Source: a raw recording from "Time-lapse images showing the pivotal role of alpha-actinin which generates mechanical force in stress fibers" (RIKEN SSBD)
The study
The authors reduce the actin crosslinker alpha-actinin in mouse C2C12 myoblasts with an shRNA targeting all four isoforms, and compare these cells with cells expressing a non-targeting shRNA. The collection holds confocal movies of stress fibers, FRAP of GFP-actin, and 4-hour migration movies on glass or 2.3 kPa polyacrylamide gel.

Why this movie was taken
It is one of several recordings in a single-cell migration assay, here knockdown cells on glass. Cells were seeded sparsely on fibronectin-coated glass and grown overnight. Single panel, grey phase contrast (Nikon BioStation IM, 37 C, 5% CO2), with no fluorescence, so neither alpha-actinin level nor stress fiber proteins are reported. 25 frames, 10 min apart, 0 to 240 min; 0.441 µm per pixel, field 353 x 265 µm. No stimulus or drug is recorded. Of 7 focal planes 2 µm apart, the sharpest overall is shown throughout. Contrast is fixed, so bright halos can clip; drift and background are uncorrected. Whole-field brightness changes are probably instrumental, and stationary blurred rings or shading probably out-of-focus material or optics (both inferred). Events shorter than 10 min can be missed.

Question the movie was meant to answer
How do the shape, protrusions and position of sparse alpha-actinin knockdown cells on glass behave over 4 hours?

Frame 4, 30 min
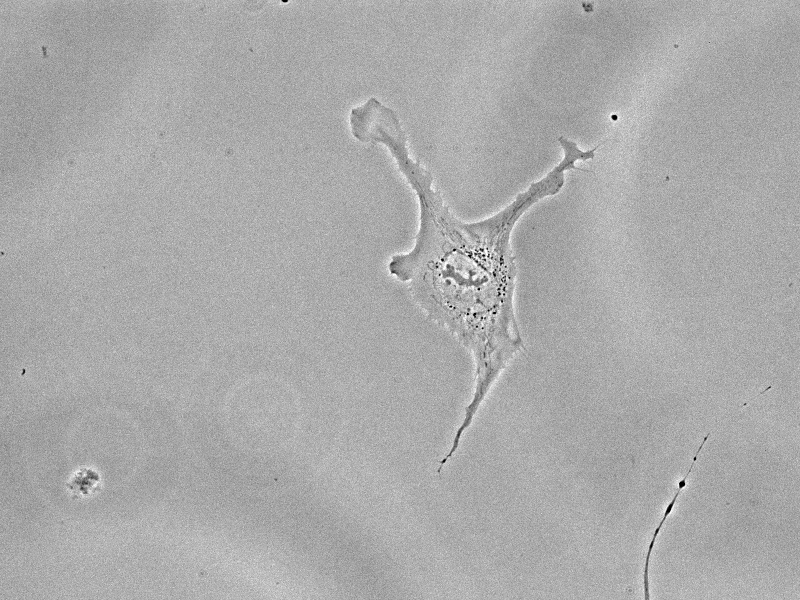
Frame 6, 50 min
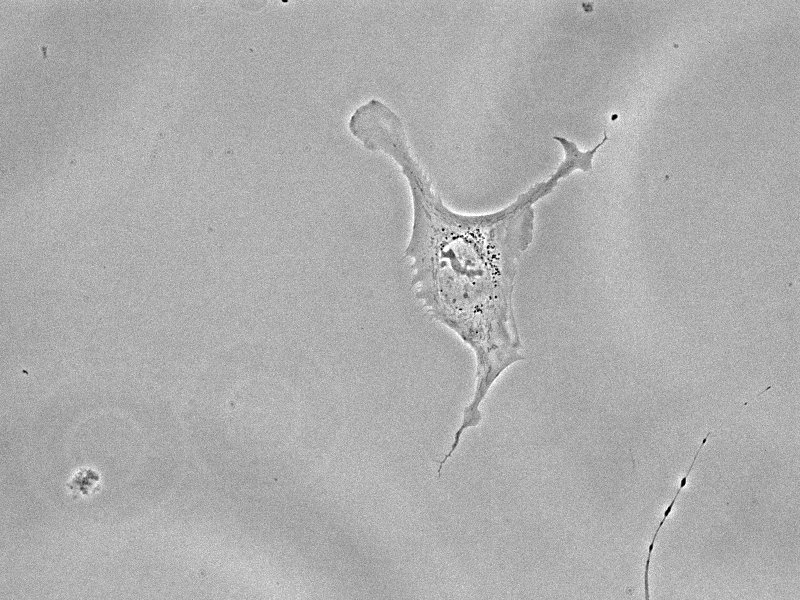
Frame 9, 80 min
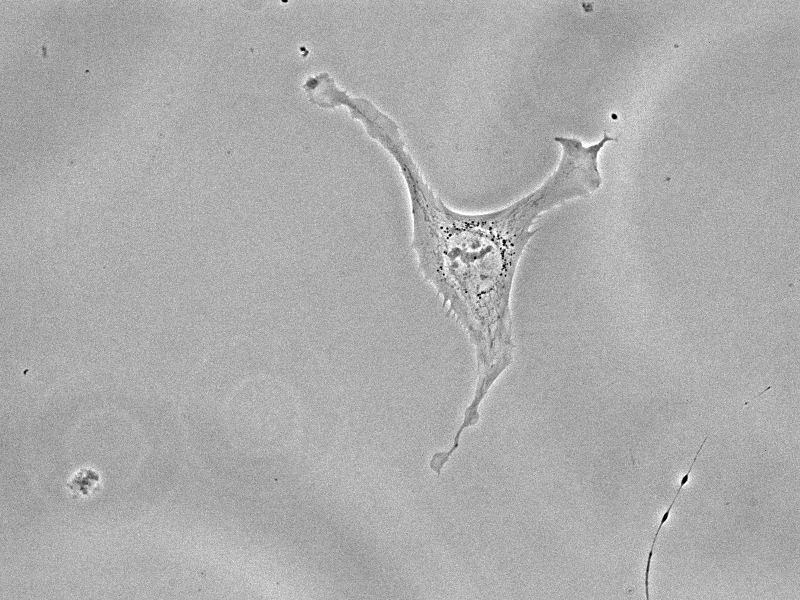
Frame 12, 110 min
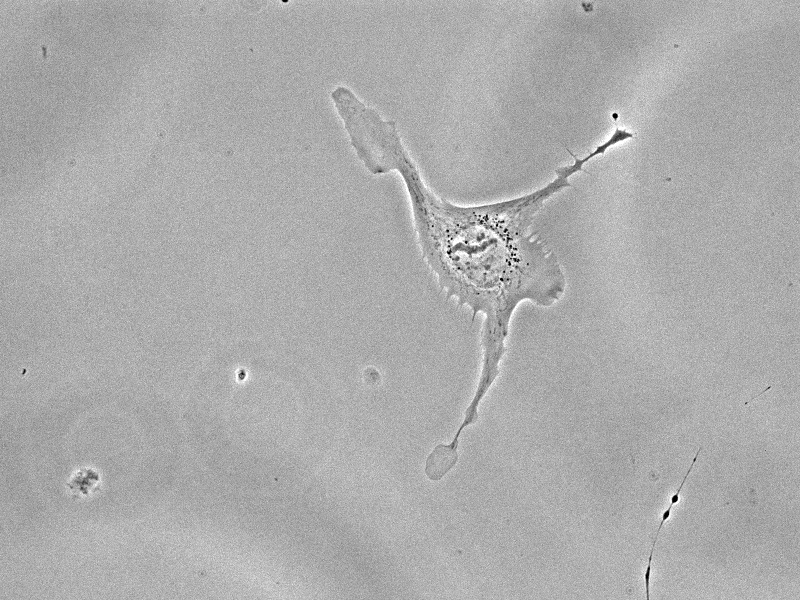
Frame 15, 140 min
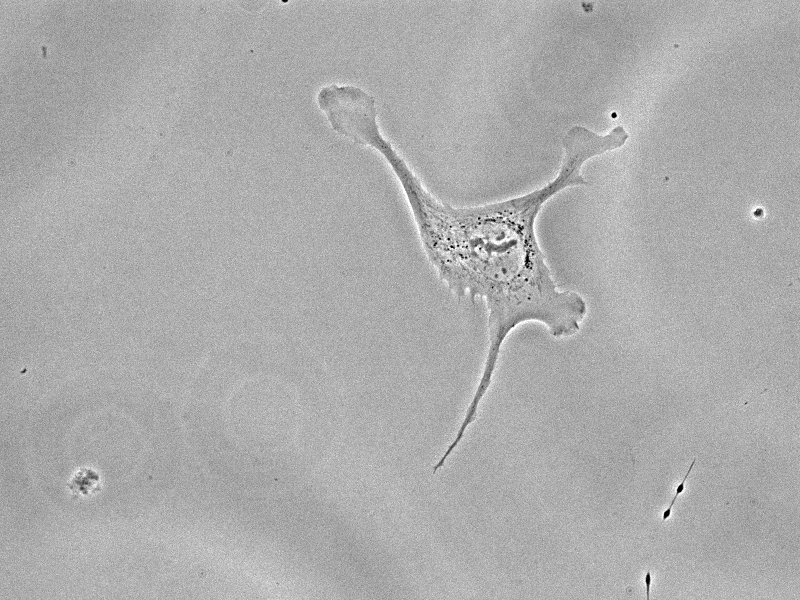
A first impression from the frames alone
Recurrent outward-travelling lamellae on two arms, with the tip often failing as the next one approaches. Seen: separate lamellae swell along the main arm at 40, 80, 100, 130 and 150 min, and along the beaded arm at 50-80, 120-130, 180-190, 220 and 230-240 min. Most reach and merge with the tip. The tip fan often shrinks or draws back while a lamella lies behind it (main arm 40-50, 100-110, 130 min; beaded arm 210-220, 240 min). On the main arm they recur every 20-40 min until about 150 min, then stop while the arm thins. Known: actin waves travel along neuronal processes and can transiently pull back growth cones. Inference: a myoblast with long thin arms may run a similar excitable actin cycle, with each arm cycling on its own. Whether alpha-actinin loss promotes it is unknown. At 10 min sampling, two lamellae could be mistaken for one moving lamella.

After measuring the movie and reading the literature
Swellings appear along a myoblast's thin arms
Flat, fan-like swellings keep appearing behind the tip on two thin arms of one muscle precursor cell; one of ten was followed sliding out to the tip, similar swellings occur in control cells, and a link to tip pull-back is not established.

What speaks against the finding comes first. Its most interesting part, that the tip fails as the next lamella approaches, needs tip setbacks to be commoner when a lamella is behind. Over both arms the tip moved back in 5 of 14 intervals beginning with a lamella and 8 of 26 without (displacements). Tip-fan area does not fall either. One arm taken alone agrees with the claim (4 of 5, mean -5.2 against +3.9 um), the other does not (1 of 9). Several tests were run on unblinded hand marks, so I treat coupling as not established.

What is seen is simpler. On two long thin arms of one cell, about ten flat fan-like lamellae swell on the shaft, separated from the tip fan by a narrow neck. Debris drifts at most 0.1 px and no frame is repeated. One focal plane was chosen at each time, without projection or averaging, so the forms are not made by processing.

Travel is clear in one of the ten. The beaded-arm lamella leaves the body edge at 40-50 min and nears the tip by 80 min at about 0.9-1.3 um/min. Others are seen in one or two frames, where two lamellae could pass for one. An arm-width cross-correlation found no significant outward bias on either arm, although it detected a synthetic moving packet; the masks are coarse, so this negative is weak. A second travelling example appears in one other knockdown movie.

The behaviour is not a mark of alpha-actinin loss. Shaft lamellae were found by eye in all five other movies, clear in three and weak in two. One clear and one weak case are non-targeting controls. Rates by genotype were not compared.

The nearest paper I opened is PMC7374753: elongated cells on suspended fibres, C2C12 among the lines, carry ruffles resembling actin waves along the body at 6.6 um/min. In neurons, growth-cone-like waves run out at 2-3 um/min and draw the growth cone back 15-20 um before merging (PMC5741660). What may be left as new is only the setting, C2C12 arms on flat glass. Actin, excitability and any pull on the tip are inferred or untested, because the movie is phase contrast at 10 min steps. The source paper could not be read; the dataset record does not mention the behaviour.

The deciding test is F-actin imaging every few seconds to tens of seconds in control and knockdown cells, with tip position scored blind before and after each lamella.

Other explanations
1) Independent lamellae that appear and die in place, with tips retracting on their own (about 40%). For: no significant directional bias; most events seen in one or two frames; pooled tip setbacks about as common without a lamella. Against: beaded arm 40-80 min and knockdown _8 frames 16-20.
2) Tip failure first, with a fresh lamella forming behind as a replacement. Cannot be excluded at 10 min. For: beaded tip already a thread at 110 min, fan at 120 min. Can coexist with travel.
3) A consequence of alpha-actinin loss. Not supported: similar forms in both control movies, though one is weak. A difference in rate is untested.
4) Imaging artefact: excluded for the existence of the lamellae (sharp in raw frames; drift at most 0.1 px). The movie shows one chosen focal plane per time, not a projection or average; plane choice could alter contrast or thin edges but would not make a fan with its own neck and halo. The 10 min sampling can turn two lamellae into one apparently moving one. The chosen arms are the reader's excerpt, which favours visible events.

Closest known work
Nearest opened: PMC7374753 (passages): elongated cells on suspended fibres, C2C12 among the lines, with membrane ruffles resembling cyclic actin waves that travel along the body at 6.58 um/min. Same: travelling ruffles in non-neuronal cells, C2C12 included. Differs: suspended fibres, faster, spiralling, no tip coupling in the passages read. It cites Guetta-Terrier 2015, J Cell Biol, 'Protrusive waves guide 3D cell migration along nanofibers' (not opened; title only).
PMC5741660 (opened, passages): neuronal actin waves, growth-cone-like, 2-3 per hour, 2-3 um/min, mainly anterograde; the growth cone retracts 15-20 um, merges with the wave, then advances. Same: shape, recurrence, merging. Differs: neurons, faster, regular tip retraction, actin imaged.
PMC3914813 (not opened, abstract): transient lamellipodia and protrusions travelling along the cell perimeter.
PMC13538037 (not opened, abstract): soma-initiated oscillatory actin programme in neurons.
PMC11347286 (opened, passages): alpha-actinin loss in C2C12; no such lamellae in those passages.
Left as new: at most the same kind of lamella on arms of C2C12 cells on flat glass.

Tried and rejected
First local-contrast segmentation swallowed background shading near the beaded arm; replaced by median-background subtraction, which still includes halo and the debris bead, so width and tip area are coarse. Beaded-arm path at 40 min took a wrong route and was dropped from the whole-arm window. Whole-movie directional correlation: no significant bias. Tip-area drop with a lamella: not found. Tip pull-back: one arm only, not in pooled counts. Knockdown-specific reading: rejected on the two controls. My earlier count of two refills in control NT_0203_11 was narrowed to one, because the frame 20 blob may be a side branch. Not done: blind scoring, rates by genotype, tip tracking in other movies, fast or actin imaging (not available).

